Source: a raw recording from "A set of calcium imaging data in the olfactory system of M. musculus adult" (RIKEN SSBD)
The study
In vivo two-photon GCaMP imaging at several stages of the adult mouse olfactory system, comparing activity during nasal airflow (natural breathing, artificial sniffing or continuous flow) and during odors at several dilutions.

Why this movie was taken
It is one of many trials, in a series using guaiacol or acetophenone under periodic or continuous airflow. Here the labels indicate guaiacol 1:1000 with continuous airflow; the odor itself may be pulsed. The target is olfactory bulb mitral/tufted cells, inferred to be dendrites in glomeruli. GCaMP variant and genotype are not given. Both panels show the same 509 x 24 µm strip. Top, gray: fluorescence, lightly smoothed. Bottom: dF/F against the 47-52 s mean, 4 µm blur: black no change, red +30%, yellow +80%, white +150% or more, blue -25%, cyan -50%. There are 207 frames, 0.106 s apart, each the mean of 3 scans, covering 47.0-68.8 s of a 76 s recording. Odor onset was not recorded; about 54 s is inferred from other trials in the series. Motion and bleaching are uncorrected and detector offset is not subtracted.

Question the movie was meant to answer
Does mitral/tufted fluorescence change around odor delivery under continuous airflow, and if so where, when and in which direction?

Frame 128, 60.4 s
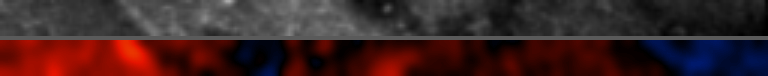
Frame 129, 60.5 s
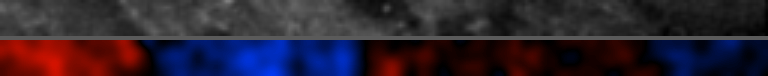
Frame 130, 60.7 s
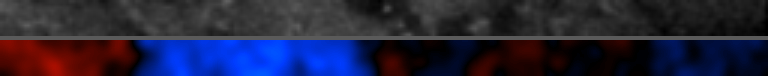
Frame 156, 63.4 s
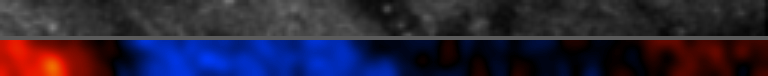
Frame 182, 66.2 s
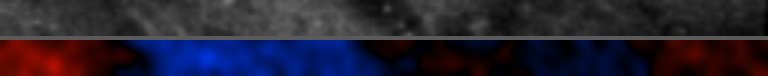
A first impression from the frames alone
Neighbouring territory gains activity as the bright glomerulus is silenced. The frames show the outer part of this neuropil rising from about 14% to 25-30% above rest at 61-62 s, just as the bright glomerulus reaches its floor, then staying raised for seconds. The two states meet at a fairly sharp border. Light from a glomerulus that is below its own baseline cannot cause a rise. Inference: this could be an odor-offset response, persistent drive in another glomerulus, or release from lateral inhibition when the strong glomerulus stops. The coincidence in time makes release worth testing but does not prove it.

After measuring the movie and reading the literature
Patch beside a silenced glomerulus stays lit
In a mouse smell centre, a dim patch beside a strongly responding unit dims and then brightens again after guaiacol ends (clearly in 2 of 3 trials) and stays lit for seconds, but it does not after acetophenone (0 of 3) although the strong unit falls silent just as deeply, so that silencing alone is not enough to cause it.

What cannot be tested comes first: these files hold no manipulation of the bright glomerulus, so whether its silencing causes anything in the neighbour is open.

The brightening is real. After the last guaiacol pulse the outer neuropil dips to +39% and climbs to +54% within about a second while the bright glomerulus sits near -50%. The rise is three times the largest equivalent baseline fluctuation, appears in every half of the patch and survives different windows. It occurs in 2 of 3 guaiacol trials; the periodic-airflow trial keeps a raised level but shows no clear rise. Lateral motion, saturation, global drift and frame averaging do not explain it; axial motion cannot be checked.

Two corrections. The rise refills a dip, since the patch averaged +57% during the odor. And the raised part has its own edge about 35 um from the glomerulus, with only a faint tail to the border.

Is it release? Acetophenone drives and then silences the same glomerulus as deeply, and in 0 of 3 such trials does the patch rise. Silencing alone is therefore not sufficient. Also, the patch's uncorrected fluorescence climbs pulse by pulse during guaiacol in 3 of 3 trials, against 0 of 3 with acetophenone, while the strip between patch and glomerulus stays nearly flat in guaiacol. That climb starts seconds before the glomerulus falls below baseline. Together these favour a slow, odor-specific response that outlasts the stimulus.

Several measurements go the other way. Measured over the adjacent strip, the patch steps up at offset by more than its earlier ramp predicts in 3 of 3 guaiacol trials; measured over distant neuropil, it does not. The outer-minus-inner ramp is positive in 6 of 6 trials, so it is no sign of guaiacol by itself. The glomerulus declines through the odor, so graded disinhibition could run in parallel. An OFF response from wider inhibition therefore remains a serious rival.

The first reader listed offset response, persistent drive and release. Persistent drive is favoured, release by this particular glomerulus is not, and the argument that spilled light cannot cause the rise holds.

Slow and prolonged responses that differ between glomeruli are described for glutamate input to mitral/tufted dendrites (PMC8059884), and persistent OFF activity with suppression of formerly active glomeruli in mitral/tufted imaging (PMC13066794). Lateral inhibition comes from few surrounding glomeruli (PMC6367436). What remains is one local example, in one strip and probably one animal. The likely source, Iwata and colleagues 2017, known here only by citation, was not readable, and the record has no text.

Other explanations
1) Release from inhibition by the bright glomerulus. For: rise in 2 of 3 guaiacol trials just after G reaches its floor (step fit +0.61 and +0.82 s after G's baseline crossing); offset step over the near background in 3 of 3 guaiacol trials and in 145 (-2.2 extrapolated, 3.5 observed). Against: no rise in 0 of 3 acetophenone trials with equal silencing; climb begins before G's silencing. About 0.12.
2) OFF response or release from wider odor-evoked inhibition. For: local signal about -4 early in the odor, positive after; literature precedent. Against: negative values depend on the near background (with distant background +10.5 in 149). About 0.2.
3) Scattered light or haze: likely makes up much of the pulse-locked odor signal (outer and inner strips equal, about 18 units), wrong sign for a rise while G is below baseline; L1-on-G zero-lag slope 0.004 in 146 and 145, but 0.13 in guaiacol, so leak is not directly measured. About 0.03.
4) Motion, focus, bleaching: lateral shift <=0.4 px; z untestable; odor-specific repeat in 2 of 3 against 0 of 3 argues against. About 0.05.

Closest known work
Nearest: PMC8059884 (opened, passages): glutamate onto mouse mitral/tufted dendrites shows 'prolonged increases that returned slowly to baseline after odorant offset' and 'slow, facilitating rises', differing between glomeruli for one odorant; slow rises are recruited in weakly responsive glomeruli at higher concentration. Same: slow build-up and outlasting decay in a weak unit. Differs: mostly a glutamate sensor; no comparison with a silenced neighbour in the passages read.
PMC13066794 (opened, passages): mitral/tufted glomeruli, Thy1-GCaMP6f; ON and OFF groups are anticorrelated, persist for seconds, include suppression after offset; release of odor-evoked inhibition is suggested. Same: one unit suppressed while another is raised. Differs: population scale, no local border.
PMC3578271 (opened, passages): OFF responses in juxtaglomerular neurons.
PMC6367436 (opened, passages): lateral inhibition from about 5% of surrounding glomeruli on average, lowering the prior for release by one given neighbour.
PMC3761593 (odor afterimage): not available.
Left as new: only this single local example with its acetophenone comparison.

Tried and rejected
Optical leak as the cause of the rise; lateral drift, repeated frames, saturation, global drift. Outer-minus-inner ramp as a guaiacol-specific sign: rejected, positive in 6 of 6; replaced by the uncorrected slope. My first reading that the rise is simply the ramp continuing: not established, because it depends on the background. Trial-to-trial timing: two clear rises only, uninformative. Far-right strip x 660-755 as another release case: +17% at 64-66 s in 149, +6% in 150, not pursued. PMC11908152: no match for offset terms; PMC8127944: nothing on post-odor responses in the passages returned.

